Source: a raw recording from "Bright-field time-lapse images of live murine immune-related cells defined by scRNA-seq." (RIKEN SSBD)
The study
Single live mouse cells were filmed in bright field, then isolated by an automated cell picker and profiled by single-cell RNA sequencing, which gave each cell its type. One set covers three cell lines; the other, to which this movie belongs, covers primary peripheral blood mononuclear cells (CD4+ T, CD8+ T and B cells).

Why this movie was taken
It is one of many recordings made to pair a cell's live appearance with its sequencing-defined type; it was not chosen for any event. The type of this cell is unsure: the archive lists the same recording as both a B cell and a CD8+ T cell. Greyscale transmitted light, one focal plane, Nikon Ti2-E inverted microscope, 20x objective; no marker, and brightness depends on optical contrast and focus. 30 frames, 1 min apart, 0 to 29 min. The field is 32 x 32 µm, enlarged 4x to 0.08 µm per pixel, with fixed contrast. The crop appears re-centred on the cell in each frame (inferred), so travel cannot be read, and neighbours or debris may shift because the crop moves. Other objects in view are of unknown type. No treatment or control is recorded; medium, temperature and substrate are unknown.

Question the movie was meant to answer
What do the cell's outline, size and internal texture look like over 29 min, and do they change or stay the same?

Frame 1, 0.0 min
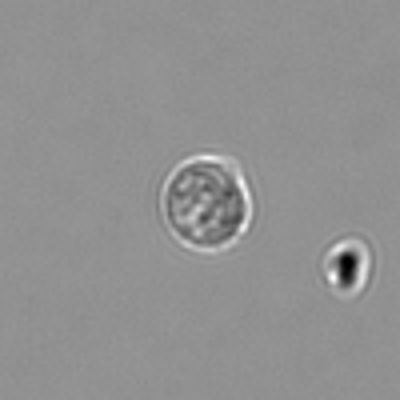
This lymphocyte, either a B cell or a CD8+ T cell, is at rest in shape: nearly round, about 7 µm across, with no spread lamella or trailing uropod. Small size is typical of unactivated mouse lymphocytes, in which a nucleus packed with condensed chromatin fills most of the cell and leaves only a thin shell of cytoplasm. Beneath the membrane, an actin-myosin cortex holds the surface under tension and keeps the cell round. When such cells receive chemokine or adhesion cues, local actin assembly can push out a front and polarise them; without these cues they usually stay round.

The mottled interior probably combines clumped chromatin with some organelles, although unstained transmitted light cannot separate them or draw the nuclear edge. The cell's smooth, continuous border suggests an intact membrane. On one flank, well to the side of the direction of the neighbouring object, the border departs from a circle at a small, faint shoulder, possibly a low bleb, a ruffle or the start of a protrusion; one frame cannot decide.

The neighbour, roughly 4 µm long and strongly contrasted, could be a small blood element, a dying cell fragment or debris. The recording now asks whether this lymphocyte keeps its outline, size and texture over 29 min; its appearance alone does not settle its type.

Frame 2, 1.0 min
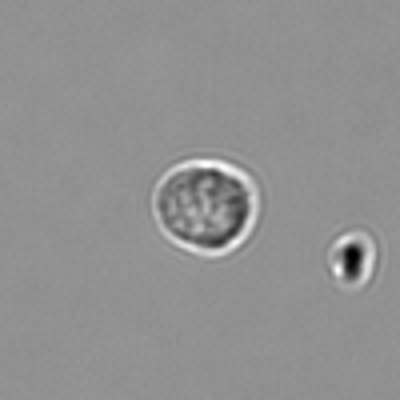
The lymphocyte changes shape within a minute, so the earlier "at rest in shape" was probably too strong. Its outline goes from nearly round to a blunt oval, about 1 µm wider across but hardly changed in height, with a slightly flattened lower flank. The shoulder no longer stands out from the border. A bleb or ruffle drawn back in by cortical actin and myosin would fit, since in other T cells blebs expand and retract within a minute (PMC7028084, in Arp3-depleted cells). A slightly irregular cell that rolled would also hide the shoulder and show a wider profile.

The internal mottling is rearranged too, which fits rotation or a shift of the nucleus and organelles. The cell's rim is broader, yet the neighbour looks almost the same, so refocusing of the whole field is unlikely; the cell itself may have tilted or changed height. The wider outline therefore does not establish swelling. The border stays continuous, and no clear front or uropod has formed.

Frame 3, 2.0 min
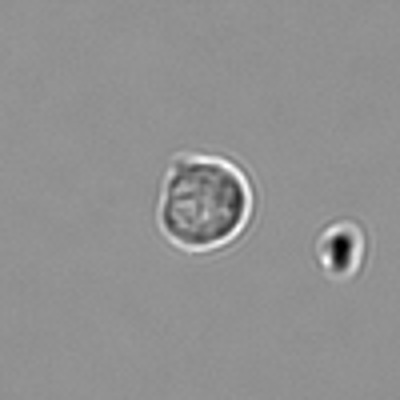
The lymphocyte now pushes out a small, blunt corner, roughly 1 µm, on the side away from the neighbour, and the border next to it runs almost straight. The corner is pale and lacks the mottling of the cell body, so it is probably cytoplasm without nucleus. Local actin assembly could push out such a point, and a bleb driven by cortical pressure is also possible. The 0 min shoulder lay about a quarter-turn away, so this is either a new site or the same bulge carried round as the cell rolled.

Meanwhile the body has lost the extra 1 µm of width, which argues against lasting swelling and favours reversible deformation or a change of orientation. The interior is rearranged again while the neighbour looks the same, placing the change in the lymphocyte. Three shapes in three frames suggest an active cortex, but a single corner is not yet a stable front or uropod.

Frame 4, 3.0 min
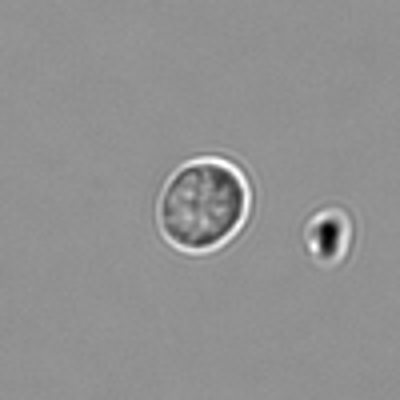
The lymphocyte has lost its pale corner within a minute and now has a smooth, slightly oval outline, so the bulge was not a stable front. Cortical actin and myosin may have pulled it back in, but rolling could also have carried it out of profile. The body is about the same size, so nothing indicates swelling or shrinkage.

The lymphocyte is also moving. It is about 1 µm closer to its neighbour, and because the neighbour keeps its place against the fixed background, the lymphocyte itself has shifted, roughly 3 µm since the start. Whether it crawls or is carried by the fluid is not yet clear. It shifts away from where the corner was. This argues against that corner having led movement; it could instead have been a brief rear attachment that let go, but that is a guess.

The mottling has regrouped into pale patches separated by darker bands, compatible with clumped chromatin seen from a new angle. The cell keeps changing shape briefly without settling into a front and uropod.

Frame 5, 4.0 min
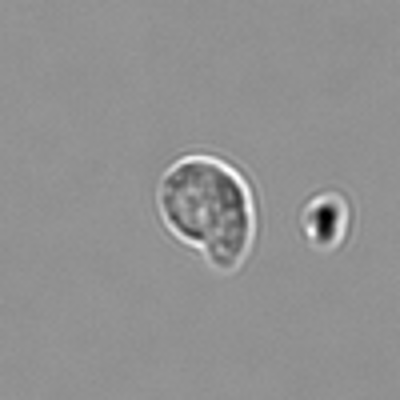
The lymphocyte now makes its largest deformation so far, extending a blunt lobe about 2 µm long from its lower flank. One side meets the body at a sharp notch, while the flank facing the neighbour runs smoothly into it. Rolling of a rigid, nearly round cell, offered earlier for the smaller changes, does not easily explain this, although a lobe hidden beneath the cell could have swung into profile.

Unlike the pale corner at 2 min, this lobe contains mottled material, so cytoplasm with organelles has probably flowed in; part of the nucleus cannot be excluded. Its fainter rim suggests a thinner or differently inclined edge. Actin assembly could drive it, as could a pressure-driven bleb.

The lobe side reaches about 3 µm further out, and the opposite side of the body follows by about 1 µm, both measured against the stationary neighbour. That fits a leading front with the body following. The lobe also points the way the cell was already travelling. The cell is now polarised in shape; whether this lasts is open.

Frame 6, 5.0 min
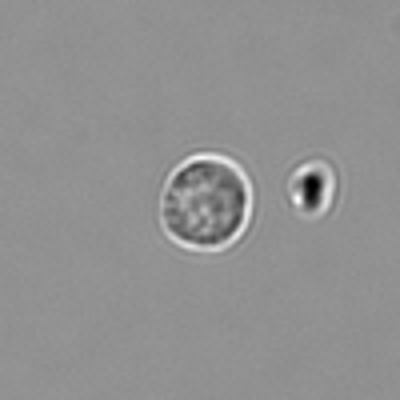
The lymphocyte has probably moved into its own lobe rather than withdrawing it. The lobe and its notch are gone, and the cell is nearly round again with a continuous rim. If the lobe had simply retracted, the lower border should have fallen back relative to the stationary neighbour; instead it lies about 1 µm beyond where the lobe tip was, while the opposite border has advanced about 2.5 µm the same way. The rear has caught up with the front, which strengthens the earlier leading-front idea and makes this a completed step of about 2 µm.

In other crawling lymphocytes, actin assembly advances the front and myosin contraction brings the nucleus and rear through after it. A similar cycle may have run here, with cortical tension then restoring the round shape. The mottling now fills the cell without a separate lobe, fitting contents that have regrouped. The polarity did not last as a visible shape: no new front or uropod is present.

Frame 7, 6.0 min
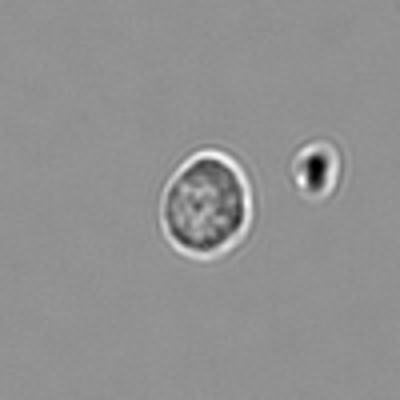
The lymphocyte keeps moving roughly the way its 4 min lobe pointed, now stretching along that path instead of sending out a separate lobe. Relative to the stationary neighbour, its leading border advances about 2 µm and its trailing border only about 1.3 µm, so the cell lengthens by almost 1 µm while its width hardly changes. The trailing end narrows and one flank beside it straightens, making the cell egg-shaped. Tilting of an already oval cell could contribute to the longer profile, but not to the travel.

Actin-driven advance at the broad front, with cortical contraction drawing in the rear, would fit. Directional bias has therefore outlasted the rounding at 5 min, even though visible polarity did not.

The pale mottling lies in the broad part, leaving a darker zone at the narrow end; the nucleus may be shifting forward, but its edge cannot be identified. Part of the central pattern is still recognisable from 5 min, so the cell has not rolled far. No distinct uropod has formed, and a longer profile alone does not show growth in volume.

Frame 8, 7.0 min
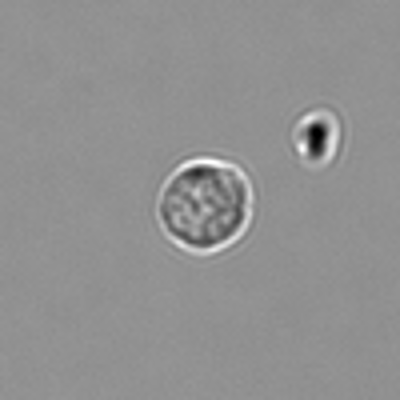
The lymphocyte has probably pulled in its rear, completing a second stretch-and-shorten cycle like that at 4-5 min. Relative to the stationary neighbour, its trailing border advances about 3 µm and its leading border about 2 µm, so the cell shortens by about 1 µm and becomes nearly round again. Myosin contraction at the back, with actin-driven advance ahead, would fit.

The central mottling keeps nearly the same pattern and orientation while the cell travels about 2.5 µm. A ball rolling that far would have turned its contents well round, so sliding or crawling fits better than rolling in this minute.

The narrow trailing end has gone, replaced by a low shoulder on the rear flank facing the neighbour, where the border kinks and the contents are paler. Contraction may have pressed cytoplasm outward there as a small bleb; a ruffle is also possible. The dark zone of the narrow end is now a compact patch beside the shoulder. The smaller profile need not mean lost volume, since the cell may have become taller.

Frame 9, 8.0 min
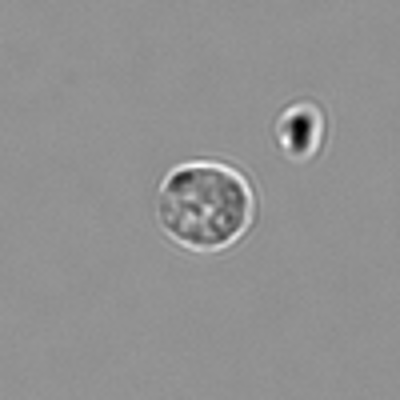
The lymphocyte has probably turned and slowed rather than begun a third stretch along its old path. It shifts about 1.5 µm relative to the stationary neighbour, mostly across its earlier direction, with both side borders moving almost equally. Along the old axis the cell shortens by about 0.5 µm, leaving a slightly flattened oval.

The shoulder seen at 7 min is gone and that flank is smoothly curved, as expected if the cortex has pulled back a bleb or ruffle, although tilting could hide it.

The compact dark patch has moved along the border, away from the neighbour, and now lies toward the rear of the new displacement. The central mottling is still recognisable and has turned by about 20-30° in the same sense, so the contents, and perhaps the whole cell, rotated together as the heading changed. In naive mouse CD8+ T cells polarised by chemokine, endo-lysosomes gather at the uropod (PMC13503823), so this patch could mark organelles near the rear, but its identity is a guess and there is no distinct uropod. The fainter border on this side is present in most frames and probably optical.

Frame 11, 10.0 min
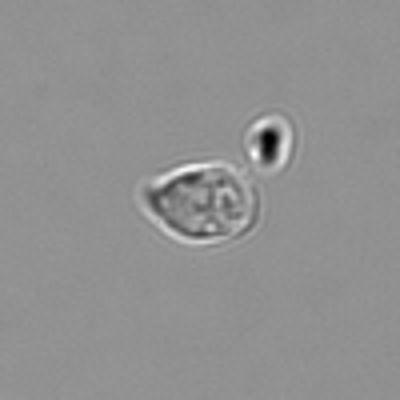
The lymphocyte probably repolarises and starts a new advance, now toward the neighbour's side rather than along its 4–7 min path. At 9 min it is still rounded and has shifted less than 1 µm relative to the neighbour. Within the next minute its broad end advances about 3.4 µm while the opposite end follows by only 1 µm, so the cell lengthens to nearly 10 µm and narrows. Neighbour drift could not produce that stretch.

The broad end carries a thin, pale margin ahead of the mottled contents, fitting an actin-rich lamella; the tapered end resembles the contracted rear, perhaps an early uropod, of other crawling lymphocytes. This is the clearest front–rear shape so far, though whether it persists is open. The front now comes close to the neighbour, but adhesion or attraction cannot be inferred.

The dark patch loses its distinct form at 9 min, so my suggestion that it marked the rear is weakened; the dark tip now could be packed cytoplasm or edge optics.

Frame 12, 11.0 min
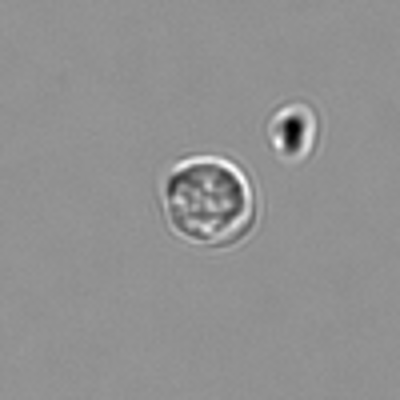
The lymphocyte has lost the front-rear shape of 10 min and rounded up, going from about 9.5 µm long to a near-circle 7.3 µm across as its short axis widens by almost 1 µm. Relative to the stationary neighbour, the tapered end hardly moves while the broad front falls back about 2 µm. This differs from 5 and 7 min, when the rear caught up: here the front was withdrawn and the cell's centre slipped back by more than 1 µm, so the step was not completed.

Cortical myosin tension, perhaps with weak adhesion at the front, could cause such a recoil. A thin crescent remains outside the mottled contents on the former front's flank farther from the neighbour; it may be residual lamella or a tilted edge. The early uropod I suggested did not persist, and only a dark patch lies near that end. The mottling has regrouped again, probably as the contents relaxed into the round cell.

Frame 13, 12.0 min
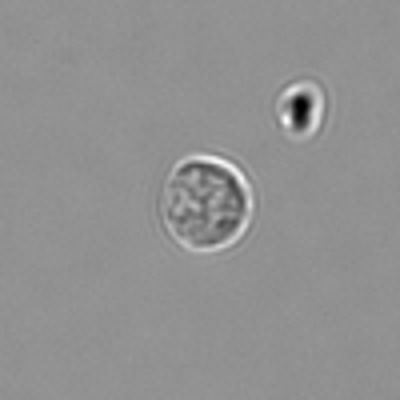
The lymphocyte has probably filled the thin crescent left at 11 min with its own contents, because the pale margin is gone and mottled material, including a dark patch, now reaches the border there. That border hardly retreats relative to the cell centre, which suits inflow better than withdrawal, although a tilted edge levelling out would look similar.

The cell also moves about 2 µm away from its stationary neighbour. The displacement runs roughly along the 4-7 min path, so the cell has resumed that course, and the advance toward the neighbour's side at 10 min was evidently brief. The forward border gains on the rear one, lengthening the cell by about 0.6 µm. Such a small change may be mere relaxation, and no front or uropod is distinct, so the shape alone does not show what drives this move.

The mottling is finer and more evenly spread while the neighbour looks unchanged, so the contents have probably rearranged or changed height; swelling cannot be inferred.

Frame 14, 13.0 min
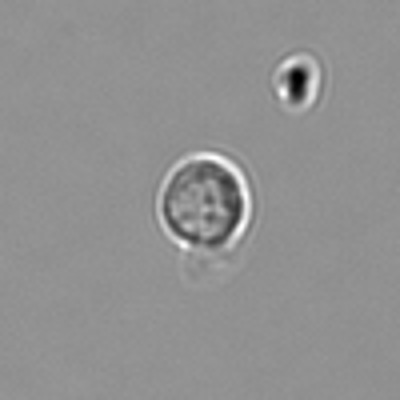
The lymphocyte has spread a thin, broad sheet from its lower flank, about 3 µm long and 5 µm wide, probably an actin-rich lamella. Its contrast is so low that it must be thin. It largely excludes the mottled contents, unlike the filled lobe at 4 min, and its uneven texture without a bright, domed rim fits a flat sheet better than a pressure-driven bleb. The bright border fades where the sheet joins, as expected if the two are continuous. Leaked material or debris beneath the cell could look similar, but the body has not shrunk or collapsed.

Relative to the stationary neighbour, the body shifts about 2 µm toward the sheet while staying round, and the sheet's edge lies about 5 µm beyond the former border. The sheet thus points along the cell's own direction of travel, which strengthens the resumed course suggested at 12 min and fits a leading edge.

The body's rim is bolder and its mottling softer, perhaps because the cell has become taller or tilted as the nucleus and organelles stay behind the front.

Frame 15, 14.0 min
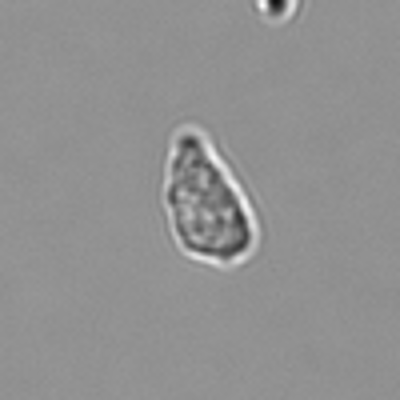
The lymphocyte has probably followed its thin sheet into a strong crawling step and is now clearly polarised. The sheet is gone, and mottled contents fill a broad front. Relative to the stationary background, that front lies 5-6 µm beyond the sheet's former edge, so advance with inflow of the body fits better than retraction. The rear border moves about 5 µm, but the body's front moves about 8.5 µm, stretching the cell to about 11.5 µm. The cell's centre travels about 7 µm in this minute, its fastest step so far, and the stretch lies along the direction of travel. Passive carriage by fluid would not readily stretch the cell this way.

Actin assembly at the front, with myosin contraction squeezing the narrow rear, would fit. The tapered rear ends in a dark, faintly rimmed tip, again resembling an early uropod. Because the nucleus normally fills most of such a cell, it has probably deformed too, and flattening may sharpen the mottling. Leakage or debris at 13 min is now less likely, since no such material remains visible beside the intact cell.

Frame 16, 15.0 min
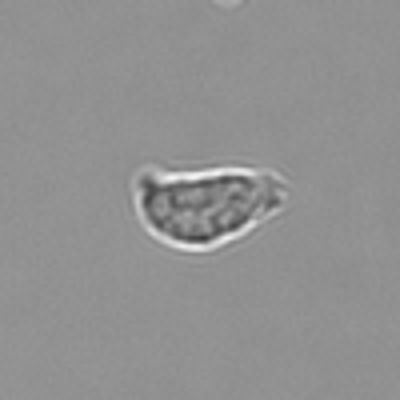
The lymphocyte has turned sharply rather than continuing straight, drawing in the old rear while a pale tip reaches out in the new direction. Its long axis has swung about 70° within a minute, yet it remains about 12 µm long. Judged against the stationary background, the old front border hardly moves, one flank reaches about 6 µm outward, and the opposite side follows by only about 1 µm. The cell's centre still advances about 4 µm, so the turn belongs to its travel.

The internal mottling is largely kept but turned by about 60° in the same sense as the long axis. The body and probably the nucleus have therefore swung round together, a pivot of the whole cell, rather than a new front growing from a body that stayed in place.

The new tip is pale, thin-edged and poor in mottling, fitting an actin-rich lamella like the 13 min sheet. A small dark nub at the other end is probably the former tapered tip, carried round and pulled in by cortical contraction. The mottling stays behind the new tip, as expected if the nucleus lags. Polarity has therefore lasted a second minute, but its direction has changed.

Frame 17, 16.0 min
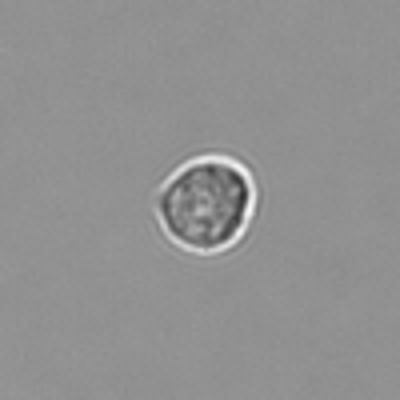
The lymphocyte has rounded up again, ending two minutes of strong polarity. Its length falls from about 12 to 8 µm while it widens by roughly 1 µm, as expected if contraction and cortical tension outcompete front growth and any adhesion. The pale leading tip and the dark rear nub are both gone. Against the stationary background, the rear advances about 3 µm while the front border falls back only about 1-2 µm, and the cell's centre moves about 1.5 µm the new way. The rear has therefore mostly caught up, as at 5 and 7 min, with partial withdrawal of the thin tip, and the turn at 15 min ends in a small completed step.

A slight corner remains on the former rear side, perhaps the last of the drawn-in tip. Its faint rim says little, because that side of the cell looks faint in most frames whatever its shape. The mottling now fills the round body, so the nucleus has probably regained a rounder shape, and the dark band along the former front side may reflect a steeper edge. The continuous border and a projected area back near that of the earlier rounded cell suggest recovery from deformation rather than injury or shrinkage.

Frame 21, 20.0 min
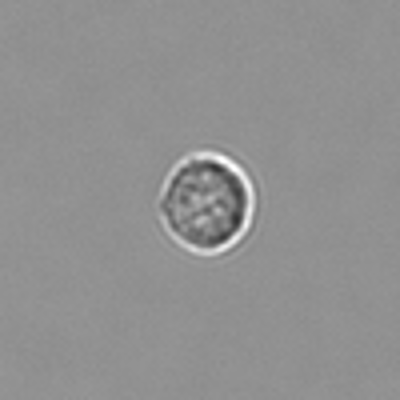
The lymphocyte keeps travelling while mostly rounded, covering about 9 µm in four minutes without rebuilding the strong polarity of 14–15 min. It continues along the heading taken in the 15 min turn, fastest at 17–19 min at about 3.6 µm per minute, with front and rear advancing almost equally. Crawling on protrusions hidden beneath the body would fit, but a round cell could also be rolled or carried by fluid.

Its cortex meanwhile makes small local deformations. At 17 min a faint, pale-edged patch interrupts the lower flank; at 18 min a blunt corner about 1 µm high, packed with dark contents, projects at the trailing side beside a nearly straight flank, like a brief contracted rear. It is gone by 19 min, when the border shows two faint gaps, one with a tiny nub, and by 20 min only a small point remains on the trailing side. Brief actin pushes or weak-cortex blebs, pulled back by myosin, would fit.

Because similar corners come and go, the 16 min corner need not have been the drawn-in tip's remnant. The mottling changes in most intervals, but from 19 to 20 min it is kept and turned by about 20°, so some of the change is rotation. Projected size stays similar, without evidence of swelling.

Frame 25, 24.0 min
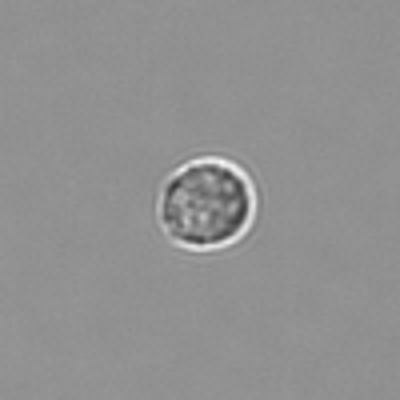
The lymphocyte keeps travelling, about 8 µm in four minutes, and keeps probing with small protrusions, but none develops into a polarised crawling shape. At 21 min a thin, pale, irregular fringe reaches about 1 µm beyond the flank opposite the former rear side, near the 19 min nub. By 22 min that site has sealed and a beaded fringe interrupts the border nearly a quarter-turn away. Both lie on the half of the cell facing its direction of travel, so they may be small leading-edge ruffles. A ruffle travelling along the cortex or a second, separate actin burst would fit, and rolling could also have carried it round. Beading suits ruffles or tiny blebs better than one smooth bleb.

The body also becomes angular at 22 min, with a broad corner across from the fringe, but barely lengthens. Unlike the 3 µm sheet at 13 min, these fringes are short and are not followed at once by stretching. By 23–24 min cortical tension has probably restored the smooth, slightly oval outline, and the cell slows to about 1.5 µm per minute. A slightly smaller profile need not mean lost volume, and the mottling keeps shifting.

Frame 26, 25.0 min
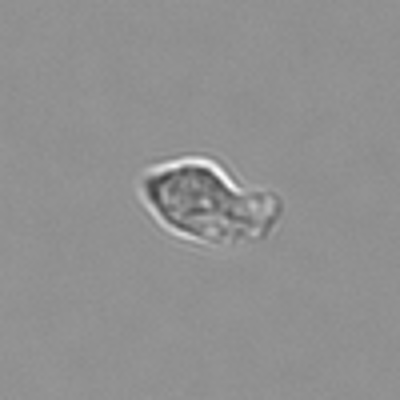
The lymphocyte has repolarised strongly within a minute, ending the rounded phase that began at 16 min and showing that its capacity for crawling shapes was not lost. It stretches from about 7 to 11 µm and narrows. At one end it extends a thin lobe about 3 µm long, and the other end tapers to a dark point.

The lobe is the front, probably pushed out by actin assembly: against the stationary background that end advances about 7 µm and the tapered end about 4 µm, along the heading the cell already had. Its weak edge contrast and missing bright rim suggest a flat lamella rather than a domed, pressure-driven bleb, and its pale and dark patches could be folds or inflowing cytoplasm and organelles. A notch marks one side of the junction; the other flank is diffuse. The nucleus probably remains in the thicker body, deformed, while myosin contraction narrows the rear.

The lobe emerges between the sites of the 21 and 22 min fringes, nearer the latter. The cell's leading side has thus kept producing protrusions, though rotation prevents linking them as one structure. Fragmentation seems less likely because the lobe remains joined to the body, yet only recovery would argue firmly against injury.

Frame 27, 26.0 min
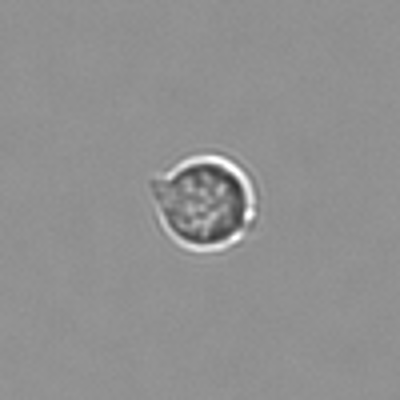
The lymphocyte has pulled out of its polarised shape within a minute by bringing its rear forward. Its length falls from about 11 to 7.5 µm as the body rounds up, and the thin lobe is gone. Against the stationary background the rear advances about 6.7 µm, while the leading border lies nearly 4 µm beyond the lobe's former tip. The lobe therefore did not recoil; the body flowed into and past it, a completed step of about 5.6 µm, as at 4–5 min but larger. Myosin contraction at the rear and cortical tension would fit. The stretched shape was brief, yet the advance continued through the rounding. Recovery to an intact, similarly sized cell makes the injury or fragmentation considered at 25 min unlikely.

Two local irregularities remain. On the rear side, a pale point about 1 µm long breaks the rim. Unlike the dark tapered rear, it looks thin and holds little mottling, so it could be an emptied rear attachment or retraction remnant; a new protrusion is less likely there. On the front side, a tiny nub beside a gap in the rim may be a small new ruffle or the lobe's remnant. Mottling again fills the round body, consistent with the nucleus regaining its shape.

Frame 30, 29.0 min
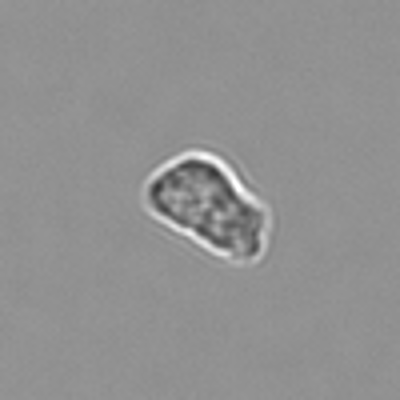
The lymphocyte first clears the irregularities left by its last bout, creeping about 1 µm per minute, then polarises again in the final minute. At 27 min the pale point on the rear side is a shorter, blunter nub with some internal texture, the nub on the front side is gone, and a broad new corner stands on the forward flank. By 28 min the border is continuous around an egg-shaped cell, as expected if cortical tension has drawn the irregularities in, though tilting could hide them.

At 29 min the cell is about 10-11 µm long, with a broad body and a narrower, blunt lobe joined by a shallow waist. The lobe end advances about 4 µm along its axis and the opposite end only about 1 µm, so the lobe is a front. Mottled contents fill it, unlike the thin one at 25 min, so cytoplasm and perhaps part of the nucleus have probably flowed in. Its uneven, faint-rimmed edge suggests actin-driven growth.

Over the recording, outline and texture change repeatedly without clear lasting swelling or shrinkage, and the cell ends about 55 µm from its starting point. Such motility shows an active cell but does not settle B versus CD8+ T identity.

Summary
This lymphocyte travels throughout the recording while alternating between a rounded shape and brief polarised ones. Although the view follows the cell, the neighbour and the faint fixed background stay together, so the cell's path can be read: about 55 µm net over a 70 µm track, or 2.4 µm per minute on average. In other crawling lymphocytes, actin assembly pushes out a front while myosin contraction draws in the rear. That cycle probably runs here, although no marker shows these proteins.

The cell starts nearly round, makes minor bulges, then extends a filled lobe at 4 min and moves into it by 5 min. It lengthens at 10 min but the front recoils at 11 min. The strongest bout begins with a thin sheet at 13 min, carries the cell 7 µm and stretches it to about 11.5 µm at 14 min, pivots at 15 min and ends in rounding at 16 min. The cell keeps moving on the new heading while mostly round, with small corners and fringes, about 17.5 µm by 24 min. It stretches to 11 µm at 25 min, flows into and past that lobe by 26 min and polarises again at 29 min. It ends the recording intact.

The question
The movie answers partly. The outline clearly changes, repeatedly and reversibly: the cell is near-round at 0, 5, 11 and 16 min but elongated at 4, 10, 14–15, 25 and 29 min. The rounded cell stays about 7–8 µm across. Its projected area is slightly larger after 16 min, by under a tenth, which a bolder rim or flattening could cause, so there is no firm sign of growth or shrinkage, and one focal plane cannot measure volume. The texture stays mottled while its pattern often rearranges. In a few intervals it is kept, unturned at 6–7 min and turned by about 20–60° at 7–8, 14–15 and 19–20 min, so rotation explains part of the change. These changes show an active cell but do not decide between B and CD8+ T identity.

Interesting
1. Elongated bouts last about 1–3 min, and the largest steps (4–7 µm per minute at 13–15 and 24–26 min) come with them; between bouts the cell moves about 0.6–3.7 µm per minute. Naive human T cells on ICAM-1 with CCL21 also alternate between adherent, faster crawling and slower, non-adherent movement (PMC10562802). I am fairly sure of the bouts, unsure whether adhesion sets them. Film many cells with an actin reporter and a contact-sensitive method on ICAM-1 and on non-adhesive surfaces.

2. Protrusions look of two kinds: thin, pale sheets (13, 25 min) and mottled, filled lobes (4, 29 min). The body moved on past the former edge of both sheets and of the 4 min lobe, so they may be early and late stages of one step rather than lamellae and blebs. Confidence is moderate for appearance, low for mechanism. Image actin and membrane every few seconds, with Arp2/3 or myosin inhibition.

3. The cell moves even when round, and four other recordings from this dataset show their cells travelling in broadly the same direction, while objects that can be followed in some of them stay put. Fluid flow or a tilted surface could therefore add to the displacement here, especially in the rounded phase; the front-then-rear steps favour crawling in the bouts. Confidence is high that the cell moved, moderate that it crawled. Compare with loose beads or fixed cells in the same well; a nuclear dye would also separate rolling from crawling.

